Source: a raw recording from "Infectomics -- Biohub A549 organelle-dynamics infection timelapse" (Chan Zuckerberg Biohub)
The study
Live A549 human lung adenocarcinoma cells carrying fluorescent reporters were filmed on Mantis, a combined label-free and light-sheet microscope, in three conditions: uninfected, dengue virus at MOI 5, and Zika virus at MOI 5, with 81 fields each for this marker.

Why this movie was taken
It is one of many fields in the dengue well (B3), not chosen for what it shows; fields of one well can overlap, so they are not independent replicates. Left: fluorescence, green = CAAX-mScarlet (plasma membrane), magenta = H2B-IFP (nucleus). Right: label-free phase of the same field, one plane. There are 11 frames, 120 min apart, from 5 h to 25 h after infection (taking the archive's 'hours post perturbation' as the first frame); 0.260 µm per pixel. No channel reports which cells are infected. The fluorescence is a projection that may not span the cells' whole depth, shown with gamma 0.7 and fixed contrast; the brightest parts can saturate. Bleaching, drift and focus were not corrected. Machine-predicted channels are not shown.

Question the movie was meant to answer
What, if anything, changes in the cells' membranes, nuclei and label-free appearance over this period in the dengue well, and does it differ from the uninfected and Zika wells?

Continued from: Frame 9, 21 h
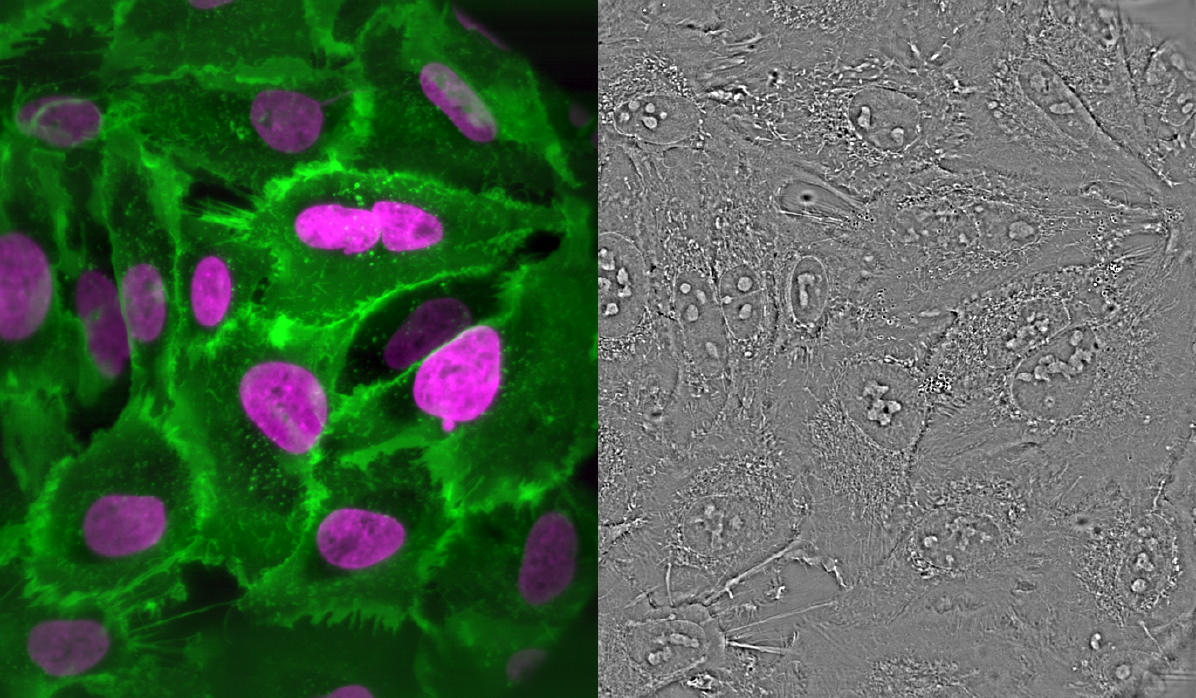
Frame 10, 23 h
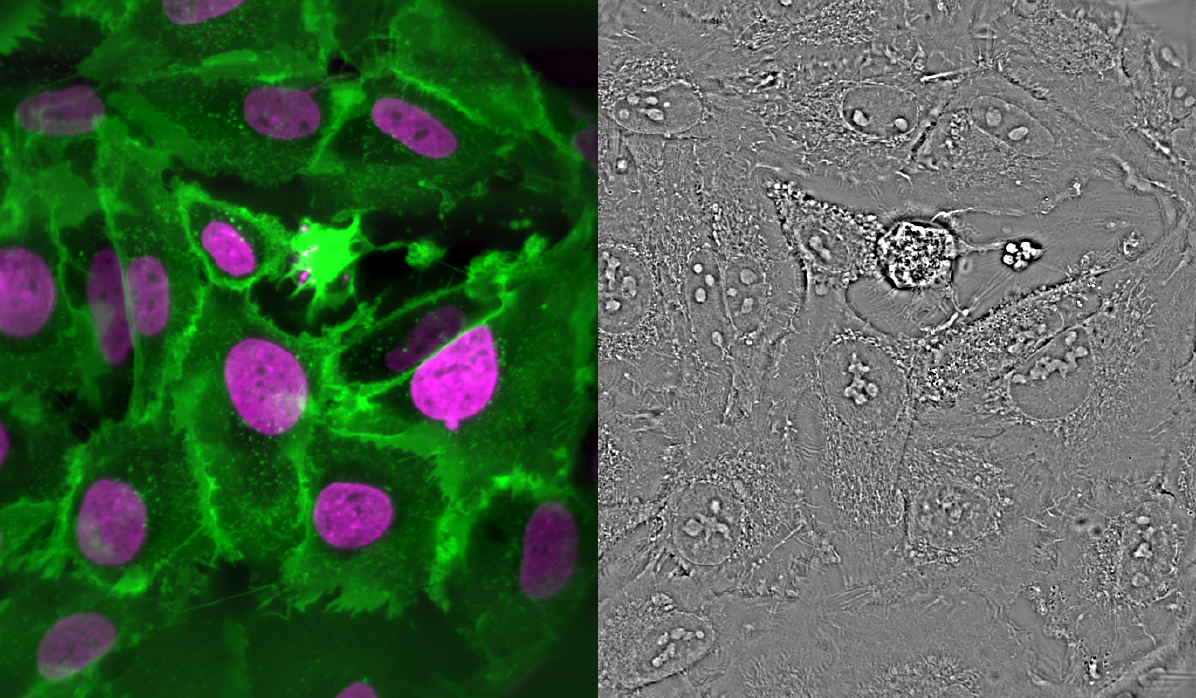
The binucleate cell has probably died by apoptosis, the first clear death in this field. Within two hours its broad sheet has collapsed into a small, vesicle-packed body with intense CAAX, consistent with membrane folding into a compact volume. Its paired nuclei are gone; only small H2B fragments show at the margin, though chromatin higher in the rounded body could be missed. A vesicle cluster on a thin tether, probably apoptotic blebs, lies where the cell had spread. Mitotic rounding would not explain this fragmentation; a lytic form of death remains possible.

The failed division is one plausible cause, since bridge damage may trigger p53, which is wild-type in A549 (PMC2939045). Tetraploidy by itself is a weaker argument, because in normal human fibroblasts failed cytokinesis alone did not arrest the cycle (PMC554097). Dengue could also kill or sensitise the cell, and one death cannot separate these.

The flat upper-centre cell still carries its broken bridge stub, about 17 µm long, yet keeps a smooth nucleus with nucleoli. The narrow migrant has moved into the vacated space and touches the remains, its granular margin perhaps reflecting contact or debris uptake. Other cells, including the dim granular one and its budded neighbour, stay intact, so there is no widespread cytopathic change.

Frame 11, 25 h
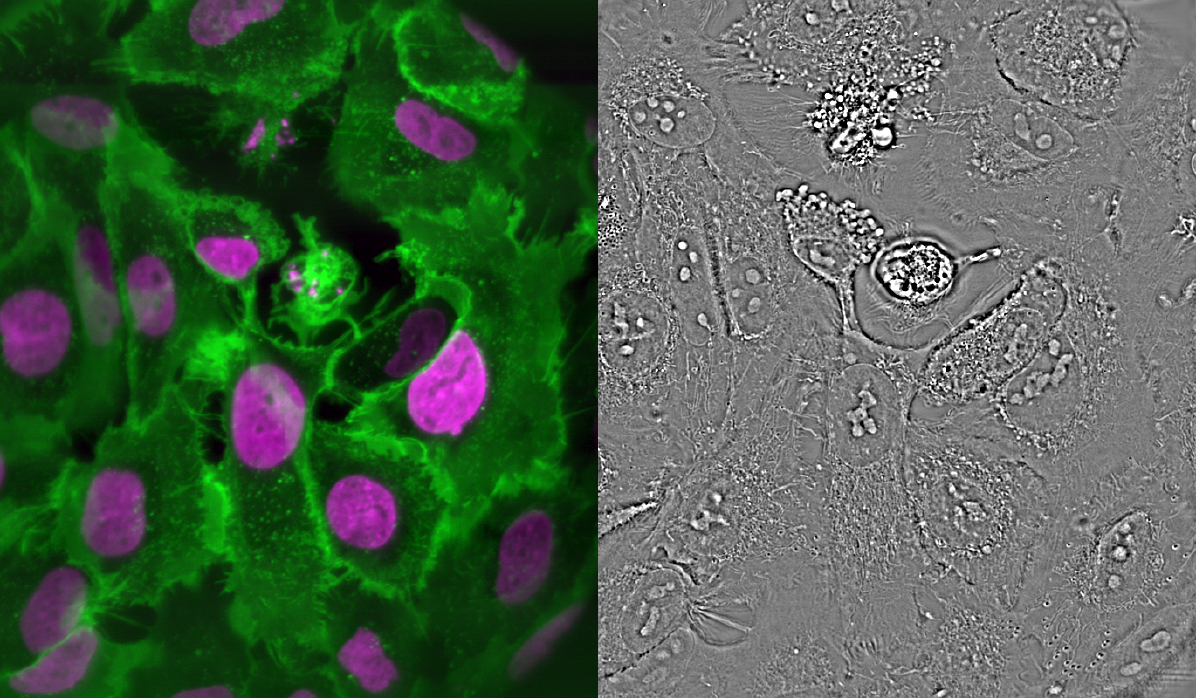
A second cell has probably died. The flat upper-centre cell, which had a smooth nucleus with nucleoli at 23 h, is now a thick, blebbed, vesicle-packed body in phase, with only scattered H2B fragments over spiky CAAX remnants. This fits apoptosis, although the projection may miss chromatin higher in the rounded cell.

This cell also came from a faulty division: its nucleus had been tied to a sister by a chromatin bridge and still carried the broken stub at 23 h. Bridge damage could therefore have contributed to both deaths. Against a simple link, the sister with the other stub keeps an unfragmented nucleus at the field's edge, and an uninfected cell in this study kept its bridge stub and survived to 25 h.

The first dead cell has become rounder, and as its CAAX dims several H2B clumps appear among membrane-bound compartments. Beside it, the former migrant has retracted, with large blebs or vesicles along its margin but a whole nucleus, so this could be early stress or attached debris.

Vesicle-packed bodies like these are also present at this hour in a second dengue field and a Zika field, but not in three uninfected fields, so a virus effect is plausible. In other work, dengue-induced A549 death became prominent only by 48 h (PMC3817122), so these would be early. Most cells stay spread and intact.

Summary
These A549 cells form a loose epithelial sheet in which adhesion, migration and division continually rebuild the borders marked by CAAX, while H2B reports chromatin. From 5 to 15 h the cells proliferated and closed many gaps. Probable divisions finished by 7 h, and one cell showed condensed mitotic chromatin at 11 h. One narrow cell crawled, squeezed between neighbours, reversed, rounded and re-spread by 21 h.

Two divisions probably left chromatin bridges. Near the top, a thin H2B thread joined two daughters at 9 h, stretched from about 6 to nearly 50 µm by 17 h, and had broken into stubs by 19 h. In the upper centre, H2B-rich sisters met at a point at 11 h and were joined by chromatin at 13 and 17 h. They came back together from 19 h and looked binucleate at 21 h. By 23 h that cell had collapsed, most consistent with apoptosis. By 25 h one daughter of the broken bridge had probably died too, and the former migrant had retracted with vesicles or blebs at its margin but an intact nucleus. Most other cells stayed spread, with smooth nuclei and nucleoli.

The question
Until 21 h, changes in membranes, nuclei and phase texture mostly fit division, bridging, migration and crowding (11, 15 and 21 h). The clear late change is local: two probable deaths, with collapsed or lost membrane, fragmented H2B and vesicle-packed bodies in phase (23 and 25 h). The comparison fields point the same way. At 25 h, strongly textured, vesicle-packed material covers roughly 1,300 to 1,600 µm² in this field, a second dengue field and a Zika field, against about 120 to 210 µm² in three uninfected fields, where rounded cells in mid-movie were mitotic. Late death therefore probably exceeds background in both virus wells, and nothing here separates dengue from Zika. This is one well per condition and few fields, two dengue fields may overlap, density differs, and no channel identifies infected cells. H2B dims in all three wells, so that is probably bleaching. Lobed nuclei, bridges and the granular dim cell are not diagnostic of infection.

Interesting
1. Both dead cells came from bridged divisions. The H2B-rich sisters probably re-fused, and the other bridge broke. I am confident of the bridges, moderately of furrow regression, and unsure that either caused death: an uninfected cell kept its stub to 25 h and survived, and dying cells in the other virus fields included some with no visible bridge. Infection might lower tolerance of bridge damage. Faster 3D imaging with midbody, DNA-damage and caspase reporters, with and without p53, would test this in infected and uninfected cells.

2. The second death and the migrant's retraction occurred close to the first dead cell. Death signals, local viral spread or debris uptake could link them, but chance is quite possible with so few events; confidence is low. Mapping deaths across fields, with caspase and dengue-antigen staining and interferon or caspase inhibition, would separate these.

3. The dim nucleus on the right narrowed and curved against its larger neighbour, which carried a small bud from about 13 h. Crowding probably deforms the nucleus, and the bud may mark a weak lamina; budded nuclei also occur in uninfected fields. I am moderately confident of the first and unsure of the second. Lamin staining, a nuclear-leakage reporter and different cell densities would test both.

